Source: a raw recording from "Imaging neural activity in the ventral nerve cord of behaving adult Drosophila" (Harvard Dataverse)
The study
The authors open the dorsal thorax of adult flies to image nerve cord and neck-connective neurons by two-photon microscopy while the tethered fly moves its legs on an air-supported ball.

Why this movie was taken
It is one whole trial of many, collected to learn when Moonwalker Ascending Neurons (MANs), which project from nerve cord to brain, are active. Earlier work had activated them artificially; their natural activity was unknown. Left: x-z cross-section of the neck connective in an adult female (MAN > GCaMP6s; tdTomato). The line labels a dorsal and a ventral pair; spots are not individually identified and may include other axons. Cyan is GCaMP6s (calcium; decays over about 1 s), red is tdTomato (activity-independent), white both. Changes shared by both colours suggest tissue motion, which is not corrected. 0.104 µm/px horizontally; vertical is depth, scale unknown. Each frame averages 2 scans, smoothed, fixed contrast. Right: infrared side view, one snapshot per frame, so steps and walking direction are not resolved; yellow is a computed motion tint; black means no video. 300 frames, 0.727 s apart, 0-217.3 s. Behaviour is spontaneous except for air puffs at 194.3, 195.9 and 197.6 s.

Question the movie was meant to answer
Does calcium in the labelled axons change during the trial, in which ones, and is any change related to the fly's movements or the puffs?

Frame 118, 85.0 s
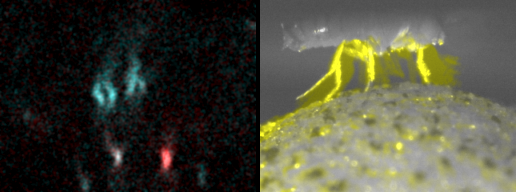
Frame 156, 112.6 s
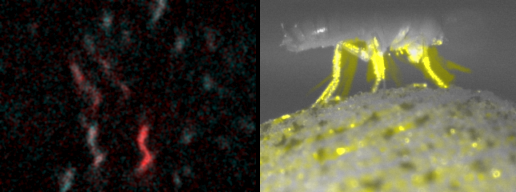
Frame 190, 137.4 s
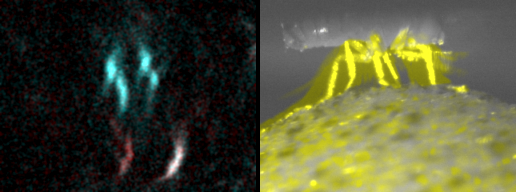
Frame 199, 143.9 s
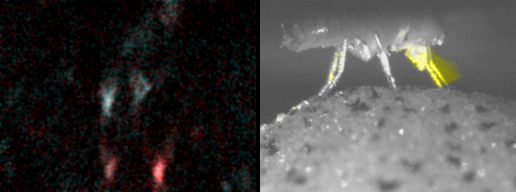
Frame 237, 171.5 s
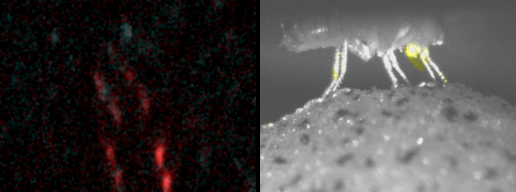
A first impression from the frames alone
Dorsal pair outlasts walking by seconds and refills late after restarts, like a slow locomotor state. Seen: both members stay GCaMP6s-rich for seconds after the ball stops (70.5, 90.1, 107.6, 121.4 and 156.3 s), then become tdTomato-dominated. They are still tdTomato-rich at 80.7 and 130.1 s, when walking has already restarted, and at 198.4-199.1 s, and refill 1-4 s later. Established: GCaMP6s decay of about 1 s does not explain five-second drains, and it cannot delay a rise. Inference: the neurons receive a slowly integrated or persistent locomotor drive, or report a later phase of each bout. The background does not predict this history dependence.

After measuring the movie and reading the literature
Slow fade mostly sensor lag; late rise patchy
Two fly neurons that report to the brain stay bright for seconds after walking stops, which a slow calcium sensor can largely explain, and they often brighten late after walking restarts, but a delay beyond chance was found in only one of four flies.

The observation is real. At all five named stops the dorsal axons are calcium-rich and then fade, with time constants of 2.3-4.1 s fitted from the peak, or 2.3-2.6 s once the fly has been still for a frame. The five bouts starting from a low level refill after 1.5-4.4 s; bouts starting higher are faster. The reference dye varies much less, though it is not independent.

The proposed cause is not established. First, what counts against my own reading. The true indicator decay in these axons is unmeasured. With the source's 1.65 s time constant, drive persists after 9 of 14 stops in 170517 fly2 and 1 of 5 in the main movie; with 2.5 s, 4 of 14 and none; with 3.3 s, the value later used by the same laboratory, 2 of 14 and none. So calling post-stop drive zero was partly circular. All long bouts in the main movie and 170517 fly2 (14 of 14) do engage the dorsal cells. Scoring shuffled video pairs, I found a slowed-ball, legs-down picture at 12 of 19 events and 6 of 19 controls, p=0.10. Pushing is therefore untested here.

What remains in favour: the premise of a one-second decay is too short. All 25 usable dorsal stops decay slower than 1.65 s, and 18 are faster than 3.3 s. Ventral axons in the same frames are about as slow: dorsal is slower in 11 of 16 paired stops, p=0.23. Those cells could themselves be persistently active, so this supports but does not prove slow readout. Rises take at most three frames in 53 of 72 events, and dorsal signal stays low through one long bout each in fly1 and fly5. Discrete inputs within bouts fit this, and fit published pushing-related tuning.

On late refilling, a delay beyond shifted controls appears in one of four flies, 170517 fly2: drive 0.10 in the first two frames against 0.34 later, in 12 of 13 bouts, under all nine bout definitions. The main movie shows no such effect under any. Thus the named late restarts are genuine examples, but not shown to be a rule for this fly.

Frame averaging, snapshot video and clipping could shift timing by a frame and lengthen some fits, not create seconds-long colour changes. Nearest paper is the source itself, PMC6197219; start- and stop-aligned timing is what is left as new. Aligning all trials to the recorded ball rotations, with decay measured in these axons, would decide it.

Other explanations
1. Slow or persistent locomotor drive: about 15%. For: residual drive at 9 of 14 stops of 170517 fly2 at tau 1.65 s, 4 of 14 at 2.5 s; 14 of 14 long bouts in main and 170517 fly2 engage the cells; 25 of 25 decays exceed 1.65 s; 24 of 72 rises last more than 3 frames (19 of 72, counting 6, 3, 6 and 4: use 19). Against: residual falls to 2 of 24 stops at tau 3.3 s; low dorsal signal in long bouts of fly1 and fly5.
2. Consistent later phase of each bout: about 15%. For: 170517 fly2, drive 0.10 in the first two frames against 0.34 after, 12 of 13 bouts, no circular shift as extreme, robust to 9 definitions. Ventral derivative correlation skewed to ventral leading by up to a frame, in main and 170517 fly2. Against: 1 of 4 flies; main 3 of 9 bouts early below late, p 0.13-0.44.
3. Motion, focus, averaging or display as the main cause: about 3%. Projection, frame averaging and peak clipping can blur starts by a frame and lengthen fits; they cannot produce multi-second colour changes with stable tdTomato.
4. True post-stop activity shorter than about 1.5 s: not excluded; the first two rest frames have nonzero drive, as would sync error or settling movements.
5. Axonal calcium clearance versus dye decay: not separable here.

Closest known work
PMC6197219 (source, opened) is nearest: same neurons and data set, dorsal events linked to six-leg pushdown. Differs: aligned to neural events. Left as new: start/stop-aligned timing, including the delay in one of four flies.
PMC10076225 (opened): MANs encode pushing and backward walking, forward walking more weakly; also PE-ANs that ramp over proboscis extensions, so integration by ascending neurons is known. Differs: no MAN start/stop latency in the passages read.
PMC9605690 (opened): decay constant 0.3/s for GCaMP6s and a warning that slow decay leaks into the next behaviour. Differs: descending neurons.
PMC11446846 (opened, passages): models MAN suppressing walking-promoting neurons. Differs: simulation.
PMC10168698 (opened, passages): brain-wide walk activity; no match found.

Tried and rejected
Ball-edge height as a measure of pushing: too noisy. Ball-motion dip at dorsal events: main only; front-leg swing minimum lower in main and fly5, not fly1 or 170517 fly2. Shuffled visual scoring: 12 of 19 against 6 of 19, p=0.10. First-event latency longer than chance: 0 of 4 movies; p_later 0.97 main, 0.53, 0.32, 0.17. It did not detect the 170517 fly2 delay that the early/late test found, so its negatives are weak. The 'zero drive after stops' test: depends on the assumed tau and is withdrawn as independent evidence. Ventral taus in fly5 were unreliable (failed or 30 s limit fits); fly1's ventral cells not measured. The claim that walking alone never drives these cells is withdrawn: 14 of 14 long bouts in two flies engage them.

